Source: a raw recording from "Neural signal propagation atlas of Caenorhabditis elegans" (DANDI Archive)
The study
The authors activate single head neurons of immobilized, awake C. elegans one at a time with a cell-sized two-photon spot while imaging calcium across the head, and compare how activity propagates with the anatomical wiring.

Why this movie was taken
It is a 59 s excerpt of one recording among 113 wild-type-background animals, collected to sample many neuron pairs; it was not chosen for what it shows. Worm 19 is an L4 larva, strain AML462, with nuclear GCaMP6s (brighter when calcium rises) and the light-activated actuator GUR-3/PRDX-2 throughout its neurons. Left: fluorescence; small spots are neuronal nuclei, much larger blobs are probably not neurons. Right: change from the first 7 s (orange up, blue down, saturating at ±100%), each frame averaged with the one before. A ring marks the laser's aim from 3 s before a pulse and is red during it. Pulses: AVHL, 7.4-7.9 s; an unidentified neuron, 38.2-38.7 s. Frames are maximum projections of about 25 planes, 2 volumes/s, so depth is lost. Motion and bleaching are uncorrected; movement gives paired orange and blue edges, and a flash only during a pulse may be laser artefact. No scale is recorded.

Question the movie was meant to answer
Does calcium change in the targeted neuron or in other neurons around each pulse, and if so where, when and in which direction?

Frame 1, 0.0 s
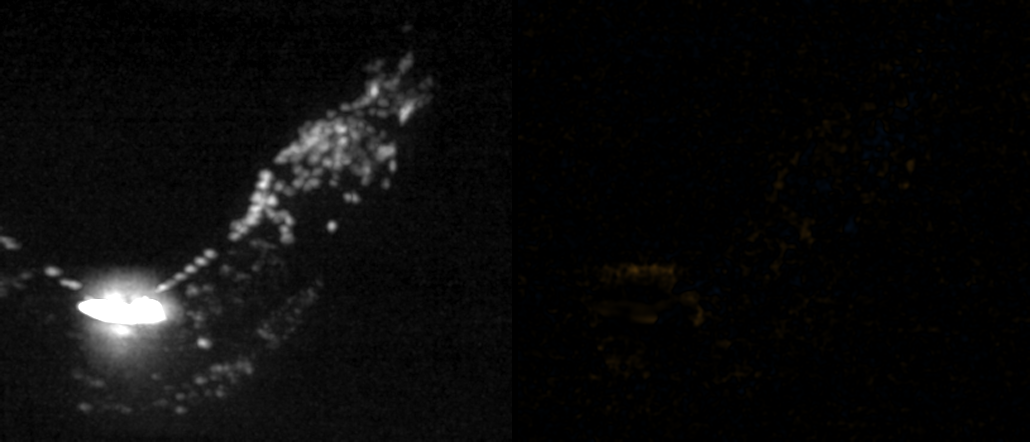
The worm's head nervous system is at rest before any stimulus. Each small bright spot is a neuron's nucleus carrying GCaMP6s: nuclei crowd into the ganglia around the nerve ring, thin out toward what is probably the nose, and trail backward in a file that is probably the ventral nerve cord. The very bright elongated body beside that file is far larger than a nucleus, so it is probably not a neuron and its signal should not be read as activity.

From other work, many C. elegans neurons signal with graded voltages through chemical synapses, gap junctions and neuropeptides. Depolarization opens calcium channels, and calcium reaches the nucleus with some delay and smoothing. GUR-3, with PRDX-2, lets light excite a neuron, so the two-photon spot should depolarize AVHL, an interneuron, at 7.4 s. The experiment asks whether calcium then rises or falls in AVHL and in its partners.

Now the change map is almost dark, with only faint, scattered increases and decreases among the head nuclei. Calcium is therefore close to its early average, which includes this moment. The weak patches could be spontaneous activity, slight movement or noise. The animal is awake, so later changes may also arise without the laser.

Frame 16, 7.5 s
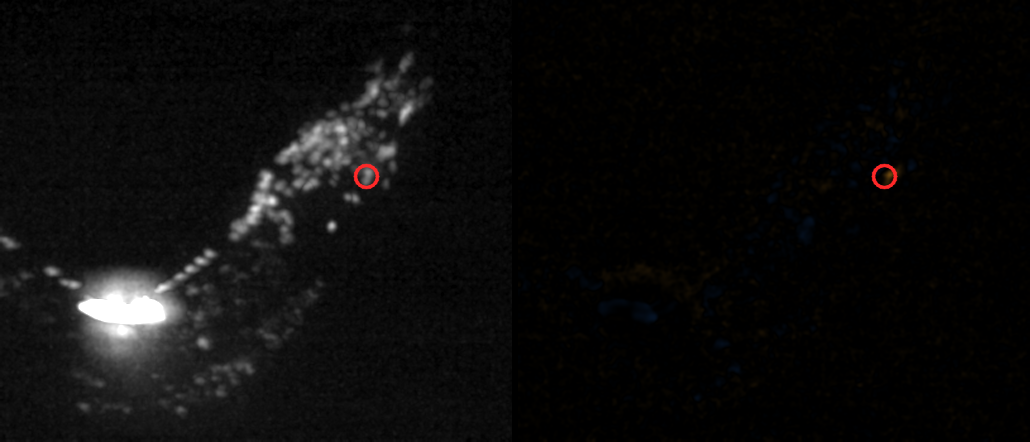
AVHL is now being driven by the laser, but the brightening at its site is more likely an optical effect of the pulse than calcium. Within this single volume, fluorescence near the aim point jumps to roughly twice its resting level while the side facing the ganglia dims, as a brief shift or mixed-in laser light would produce. The background also brightens slightly across the whole field, so stray laser light is reaching the detector. In four other worms of this dataset, most targets flash in the same way during their pulse, including one that shows no later calcium rise. A real response should outlast the pulse.

In other work, GUR-3 and PRDX-2 are needed for I2 pharyngeal neurons to respond to hydrogen peroxide and light (PMC9521893), and nuclear calcium builds up over seconds. A calcium signal in AVHL's nucleus only about 0.1 s into the pulse is therefore not expected.

The other head neurons stayed near baseline before the pulse. Weak rises and falls, including a brief dimming along the probable ventral cord, came and went without persisting, so this movie shows no spread from AVHL yet.

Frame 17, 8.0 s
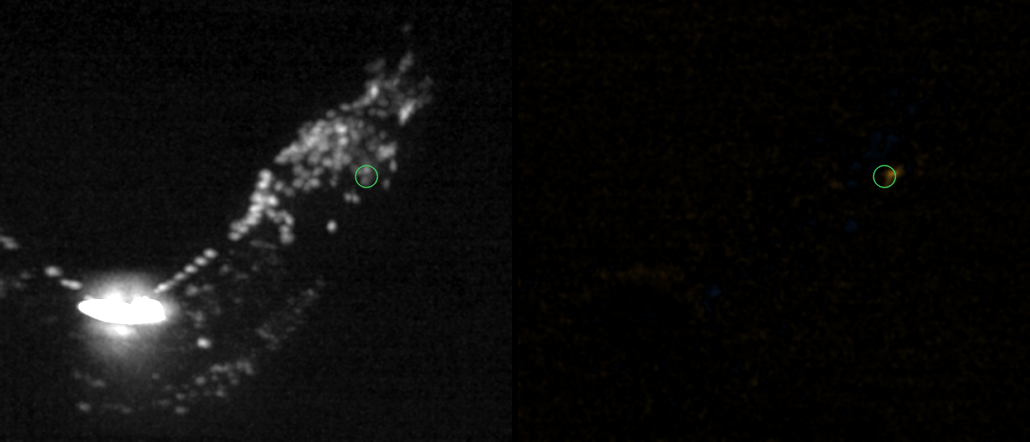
AVHL's stimulation has just ended, and its nucleus shows no calcium response yet. Fluorescence at the target has already fallen back close to rest within half a second, much faster than nuclear GCaMP6s normally clears. The local increase that remains in the change map is mostly the previous volume, which the map averages in. Stray laser light still brightens the background slightly, so this volume also overlapped the pulse. Together these make the flash an artefact of the light or a momentary shift, rather than calcium building up through GUR-3 and PRDX-2.

The increase is also off-centre, at one edge of the target and just beyond it, where no separate nucleus brightens.

Faint decreases have appeared among the nuclei beside the target, toward the crowded ganglia. Inhibition by AVHL is possible, but they are as weak as earlier flicker, and slight movement could explain them. The rest of the head and the probable ventral cord stay near baseline, so no spread is evident.

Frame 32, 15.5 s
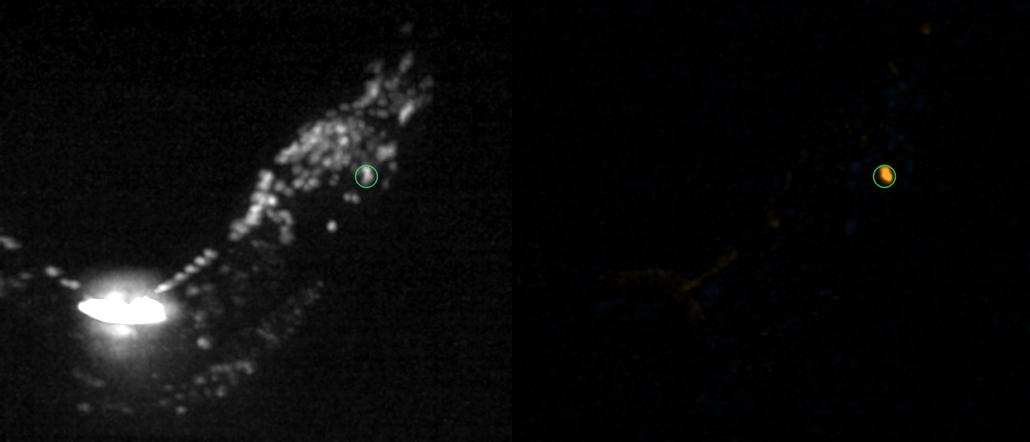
At least two overlapping nuclei at the AVHL target are now undergoing a strong calcium rise that began well after the laser stopped. The flash had vanished by 9 s and the target was still near baseline at 10.5 s. GCaMP6s then climbed from about 11 s, both in a compact nucleus at the edge nearest the ganglia, now about doubled, and in a dimmer source close to the aim point, which has roughly tripled. Both brightened in place, without a paired decrease, so movement is a poor explanation. Either could be AVHL.

The delay of about three and a half seconds fits slow GUR-3/PRDX-2 signalling and slow nuclear calcium. In four other worms of this dataset, several targeted neurons also began slow rises about 2-6 s after their pulse, which makes a response to the laser likelier than coincidence. Spontaneous activity remains possible after a single pulse.

A faint increase near the probable nose has persisted since about 11 s, almost as early as the target's, but that cell is dim and its signal noisy. The probable ventral cord alternates between rises and falls, as slight movement would produce, so spread beyond the target is not established.

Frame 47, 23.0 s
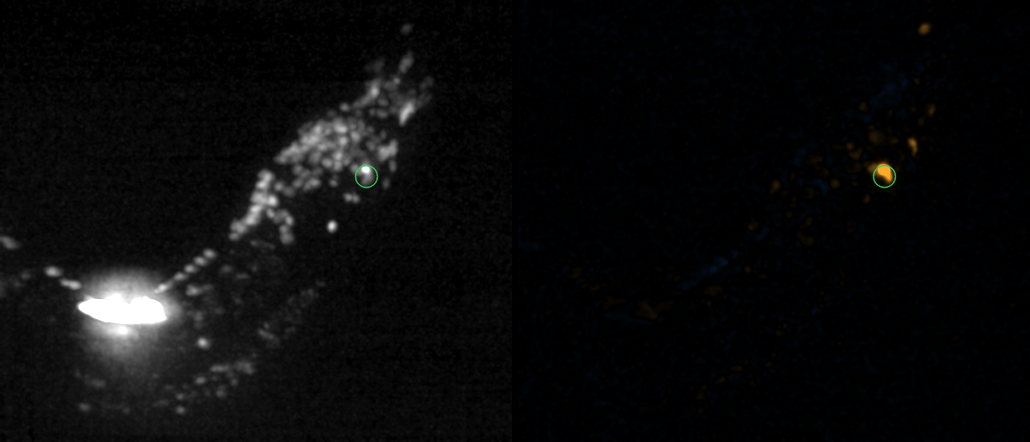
The compact nucleus at the edge of the AVHL target holds its calcium high about 15 s after the pulse, while the source nearer the aim point is already declining. The compact nucleus is at least three times its resting brightness and has been at the top of the display range since about 16-17 s, so whether it still climbs cannot be told. The source near the aim point peaked at about 15-16 s and has lost a good part of its GCaMP6s increase, as a transient response would. Two neighbouring cells are therefore following different courses: a plateau, or continuing GUR-3/PRDX-2 signalling, could hold one up while the other recovers. Which is AVHL is unclear; in other work AVH and AVJ cell bodies lie at nearly identical positions (PMC8479555).

The faint increase near the probable nose has strengthened since about 17 s, making a real calcium rise likelier there. Three more small rises began at about 19-20 s: in a nucleus just anterior to the target, in a nucleus of the nearby ganglia, and on the ganglia side of the target. They start some 12 s after the pulse. The anterior ganglia show a weak, slow decrease, and the probable ventral cord dims slightly, so movement may contribute to the smallest changes. None of these delayed rises establishes propagation from AVHL.

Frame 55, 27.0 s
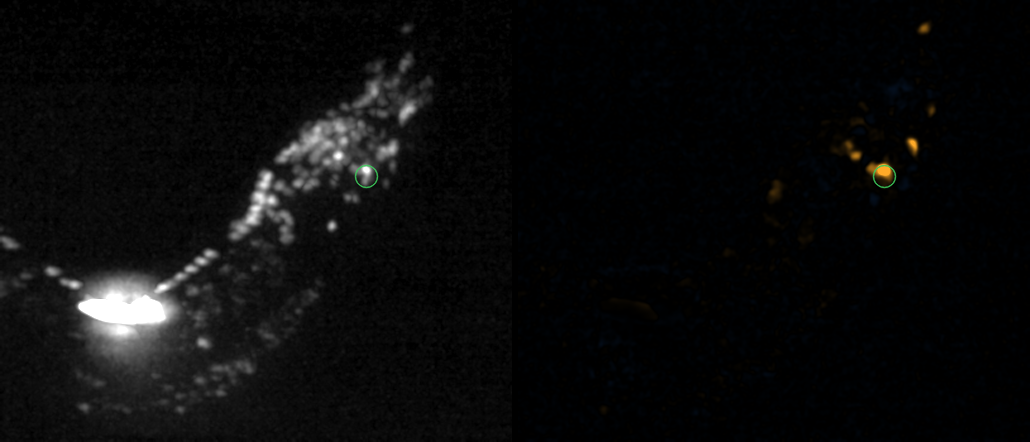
Calcium is now elevated in a small set of head neurons rather than only at the AVHL target. In the ganglia beside the target, a nucleus that began rising at about 20 s has more than doubled and now stands out in the fluorescence, with a weaker increase next to it. The nucleus just anterior to the target, rising over the same period, has brightened in place, so a real calcium rise is likely there. The nucleus near the probable nose stays elevated.

At the target, the compact nucleus remains at the top of the display range. The shrinking of the increase around it comes from the source near the aim point, whose GCaMP6s is still falling from its 15-16 s peak. A weaker increase on the ganglia side, in a neighbour, is growing.

These staggered onsets could reflect slow recruitment through synapses or neuropeptides. Most began about 12 s or more after the pulse, however, and in other work immobilized worms show spontaneous, coordinated activity, so AVHL need not be the cause. Farther back, at the front of the probable ventral cord, a patch has brightened since about 25 s; it has no matching decrease beside it, but it is recent and could still be movement.

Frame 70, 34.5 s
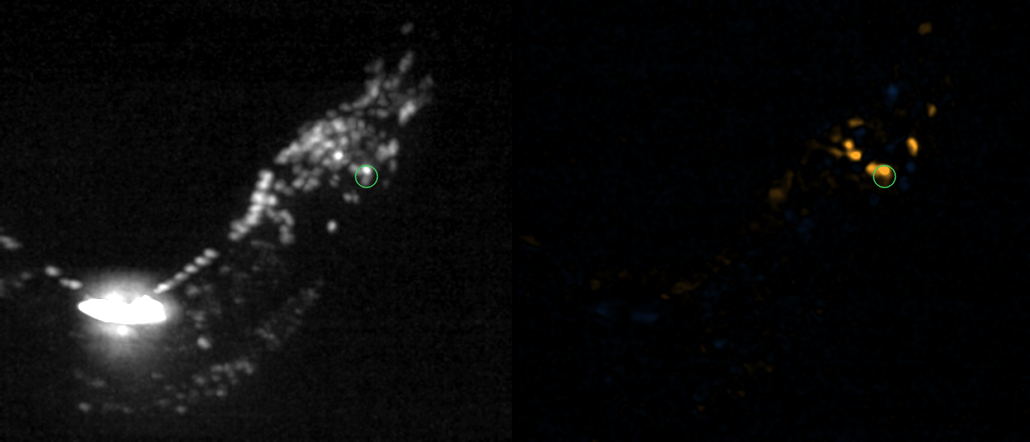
Calcium has settled into a sustained pattern in a small group of head neurons, with no laser pulse in this interval. In the ganglia beside the target, the nucleus that began rising at about 20 s has reached the top of the display range, and the one next to it has strengthened, with weaker rises in two other nuclei nearby. GCaMP6s has also about doubled in the neighbour on the ganglia side of the AVHL target. The target's compact nucleus stays high, while the source near the aim point keeps fading. The nucleus just anterior to the target holds its increase, but the one near the probable nose is fading.

These cells are therefore not changing in step. Persistent input or graded plateaus could keep some active, but spontaneous network activity remains equally possible for the later risers.

The patch at the front of the probable ventral cord has stayed up since about 25 s, now by roughly a third. It fluctuates, but one nucleus there brightens without a paired decrease, so a modest calcium rise is likely. In the anterior ganglia a decrease has deepened slowly to about a quarter. Most nuclei have not faded, so general bleaching is a poor explanation; falling calcium or local drift could cause it. The second pulse will begin from this active state, not from rest.

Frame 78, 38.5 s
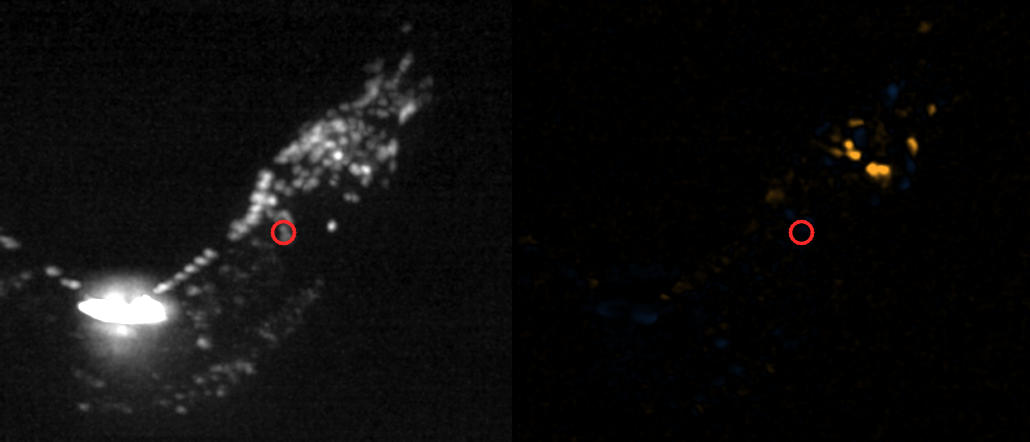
The second targeted neuron, which lies behind the main ganglia near the front of the probable ventral cord, has been under the laser for only about 0.3 s and shows no clear calcium rise. Its site stayed near baseline while the laser was only aimed, and the faint decrease there now is no larger than flicker. GUR-3/PRDX-2 signalling and nuclear calcium probably need longer, and the background brightens slightly in this volume, so stray laser light is present as it was at AVHL's pulse.

The neurons already active keep their pattern. At the old AVHL site, the compact nucleus stays high and its ganglia-side neighbour remains two to three times its resting level, dimmer than the compact nucleus although both fill the change map's range. The source near the aim point has lost most of its increase. The ganglion pair stays high. Beside it, two nuclei that have been dimming slowly for many seconds now make a clearer decrease, from falling calcium, inhibition or a small shift.

The probable ventral cord brightened almost together around 35-36 s, then faded, more like movement than travelling activity, although the nucleus at its front stays above baseline. All these changes preceded the pulse, so it cannot have caused them.

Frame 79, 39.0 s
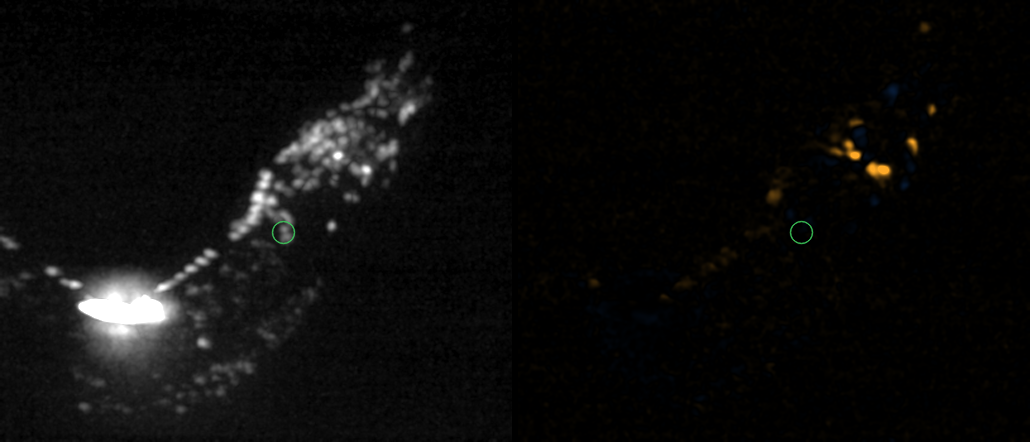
The second targeted neuron has shown no detectable calcium response just after its pulse: its GCaMP6s stays near baseline, with neither the faint decrease seen at 38.5 s nor an increase. This does not mean the stimulation failed. Only about 0.3 s has passed since the laser stopped, and GUR-3/PRDX-2 signalling and nuclear calcium could still lag, as at the AVHL target.

At that older target, the compact nucleus looks brighter, while its ganglia-side neighbour weakens. In the ganglia, one of the active pair also fades while the other stays high. Changes within half a second are faster than nuclear calcium usually allows, and the isolated nucleus near the second target has been swinging in step with that neighbour since the start, so a small shift in depth probably produces them.

The probable ventral cord brightens faintly along much of its length, which resembles earlier fluctuations. The patch near its front also strengthens within this half-second, on top of a rise that has lasted since about 25 s, well before the pulse. Neither shows propagation from the new target.

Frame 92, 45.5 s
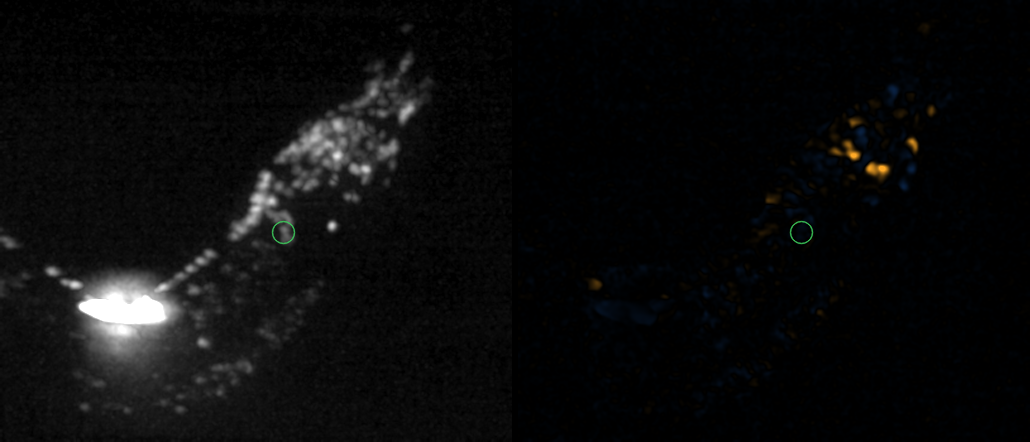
The second targeted neuron still shows no detectable calcium response, now about 7 s after its pulse. Its average GCaMP6s has stayed close to its resting level, well past the three to four seconds at which the AVHL target began rising, so slow signalling is becoming a weaker explanation. The cell may have been excited too little, have low GUR-3/PRDX-2 expression, or have been missed by the spot; a small response could also be hidden by overlapping nuclei.

At the AVHL site, the source near the aim point has returned to its resting level by about 44-45 s, some 30 s after its peak, so the transient part of the activity there is over. The compact nucleus and its ganglia-side neighbour remain above baseline. Their brightness dips at 45.5 s, as does the bright ganglion nucleus, but the front of the probable ventral cord and an isolated nucleus far behind the head dim in the same volume, so reduced sampling explains this better than calcium clearance. Fine paired increases and decreases in the ganglia also point to movement.

The nucleus just anterior to the AVHL site is still raised but declining slowly, while the one near the probable nose has lost most of its increase. The probable ventral cord brightened together around 42 s and faded again, which gives no evidence of propagation.

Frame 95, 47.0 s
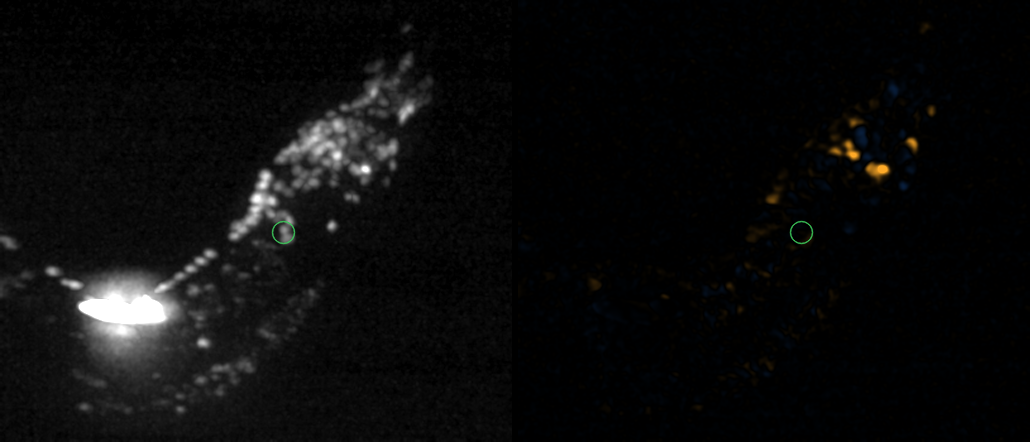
The compact nucleus at the AVHL site still holds high calcium about 39 s after its pulse. It was moderate until 46.5 s, then its GCaMP6s brightened sharply within half a second, while its ganglia-side neighbour stayed weaker and the bright ganglion nucleus dimmed. Much the same opposite changes, with a brighter compact nucleus and a weaker neighbour, appeared at 39.0 s, and an isolated nucleus far behind the head brightens here in the same half-second. A small shift in depth that samples some nuclei better and others worse would explain this recurrence more easily than calcium jumping in separate cells. The lasting elevation is probably real; these fast steps probably aren't.

The second targeted neuron remains near baseline almost 9 s after its pulse. The trace of increase at its site appears together with these sampling steps and is no larger than flicker. The nucleus just anterior to the AVHL site stays elevated, and the front of the probable ventral cord keeps its modest rise. No new neuron has clearly joined the active group.

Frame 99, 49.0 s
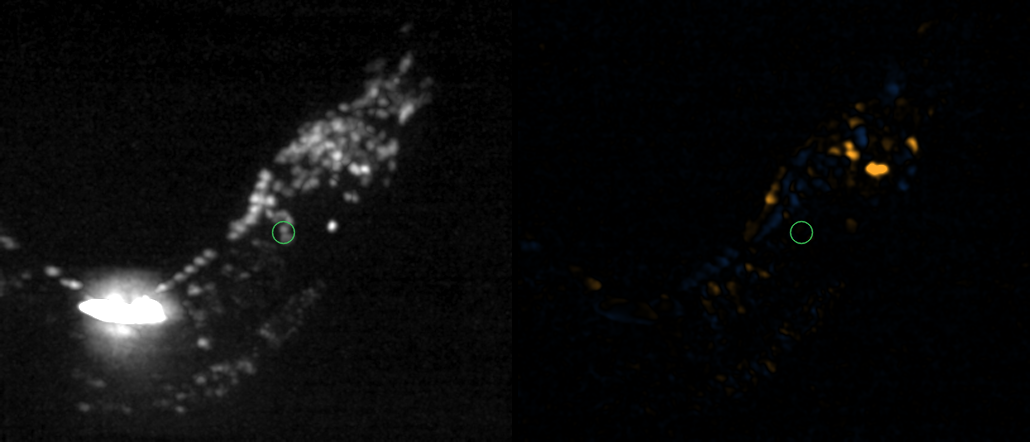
The two neighbouring nuclei at the AVHL site both remain active, and the ganglia-side one looks unusually bright because of how it is being sampled. Its GCaMP6s changed little from 47.5 to 48.5 s, then jumped by about a quarter in the last half-second while the compact nucleus dimmed. The isolated nucleus near the second target brightened in the same step, as it repeatedly does with this neighbour, and the bright ganglion nucleus fell. A shift in depth fits this better than fresh calcium entry, and the merged patch reflects the change map's limit rather than equal calcium: the compact nucleus is still the brighter. The neighbour's long elevation, well above rest through such swings, is the part that is probably real.

The animal certainly moved a little: by 49.0 s, thin paired increases and decreases run along the probable ventral cord, marking a sideways shift of a small fraction of a nucleus rather than activity.

The second targeted neuron stays near baseline more than 10 s after its pulse. The nucleus just anterior to the AVHL site and those in the ganglia remain elevated, so nothing links these changes to the second pulse.

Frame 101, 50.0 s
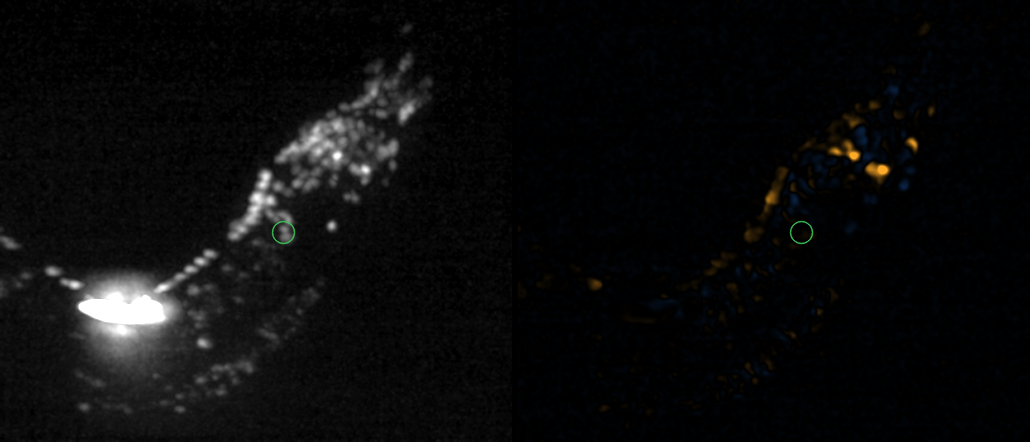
The active head neurons probably kept their calcium raised this second, while a small body movement changed how well each nucleus was sampled. At the AVHL site, the ganglia-side neighbour dimmed between 49.0 and 49.5 s, while the compact nucleus beside it stayed bright. In the same half-second, a nucleus of the active ganglion pair brightened, the isolated nucleus near the second target dimmed, and the probable ventral cord brightened, turning from mixed rises and falls to a weak increase along much of its length by 50.0 s. A depth shift explains such simultaneous, opposite steps better than separate calcium changes, since nuclear GCaMP6s usually decays over seconds.

The neighbour's quick loss confirms that its 49.0 s jump was mostly sampling, and the isolated nucleus's brightening has gone with it.

The second targeted neuron remains near baseline over 11 s after its pulse, with only a trace of signal inside the ring. The nucleus just anterior to the AVHL site stays elevated.

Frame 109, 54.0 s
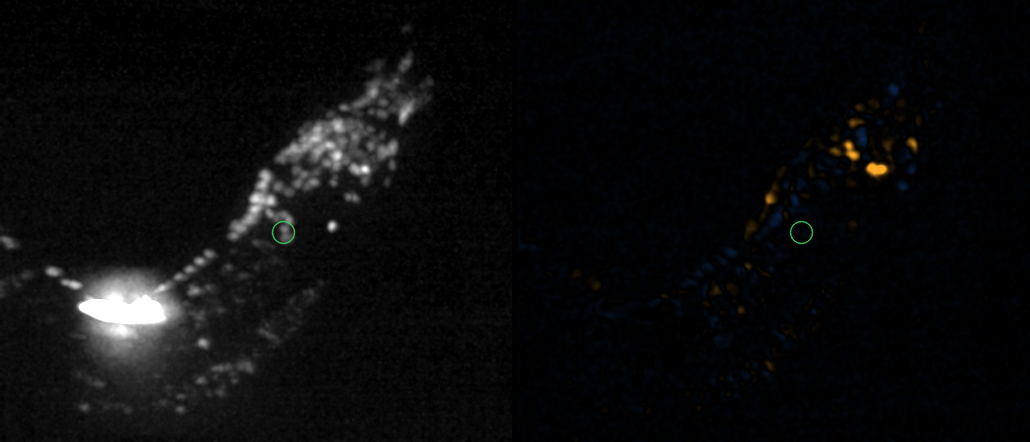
The same head neurons remain active, and body movement probably explains most of the fast change in their signals. The isolated nucleus near the second target brightens by 51.5 s, dims by 53.0 s and is bright again at 54.0 s. The bright ganglion nucleus instead swings with the probable ventral cord: both are dim at 54.0 s, when the cord shifts from a weak increase to mixed rises and falls. Such repeated swings, shared within sets of nuclei and opposite between them, fit a small back-and-forth movement in depth better than separate calcium signals. Similar swings have run since before the first pulse, so they are not a late change in activity; muscle or the pharynx may drive them.

At the AVHL site, the ganglia-side neighbour falls and recovers with the isolated nucleus, yet stays about twice its resting level or more throughout. Its sustained calcium elevation is therefore probably real, even though its fast steps are not. The compact nucleus also remains high.

The second targeted neuron stays near baseline about 15 s after its pulse, and no new cell has clearly joined the active group.

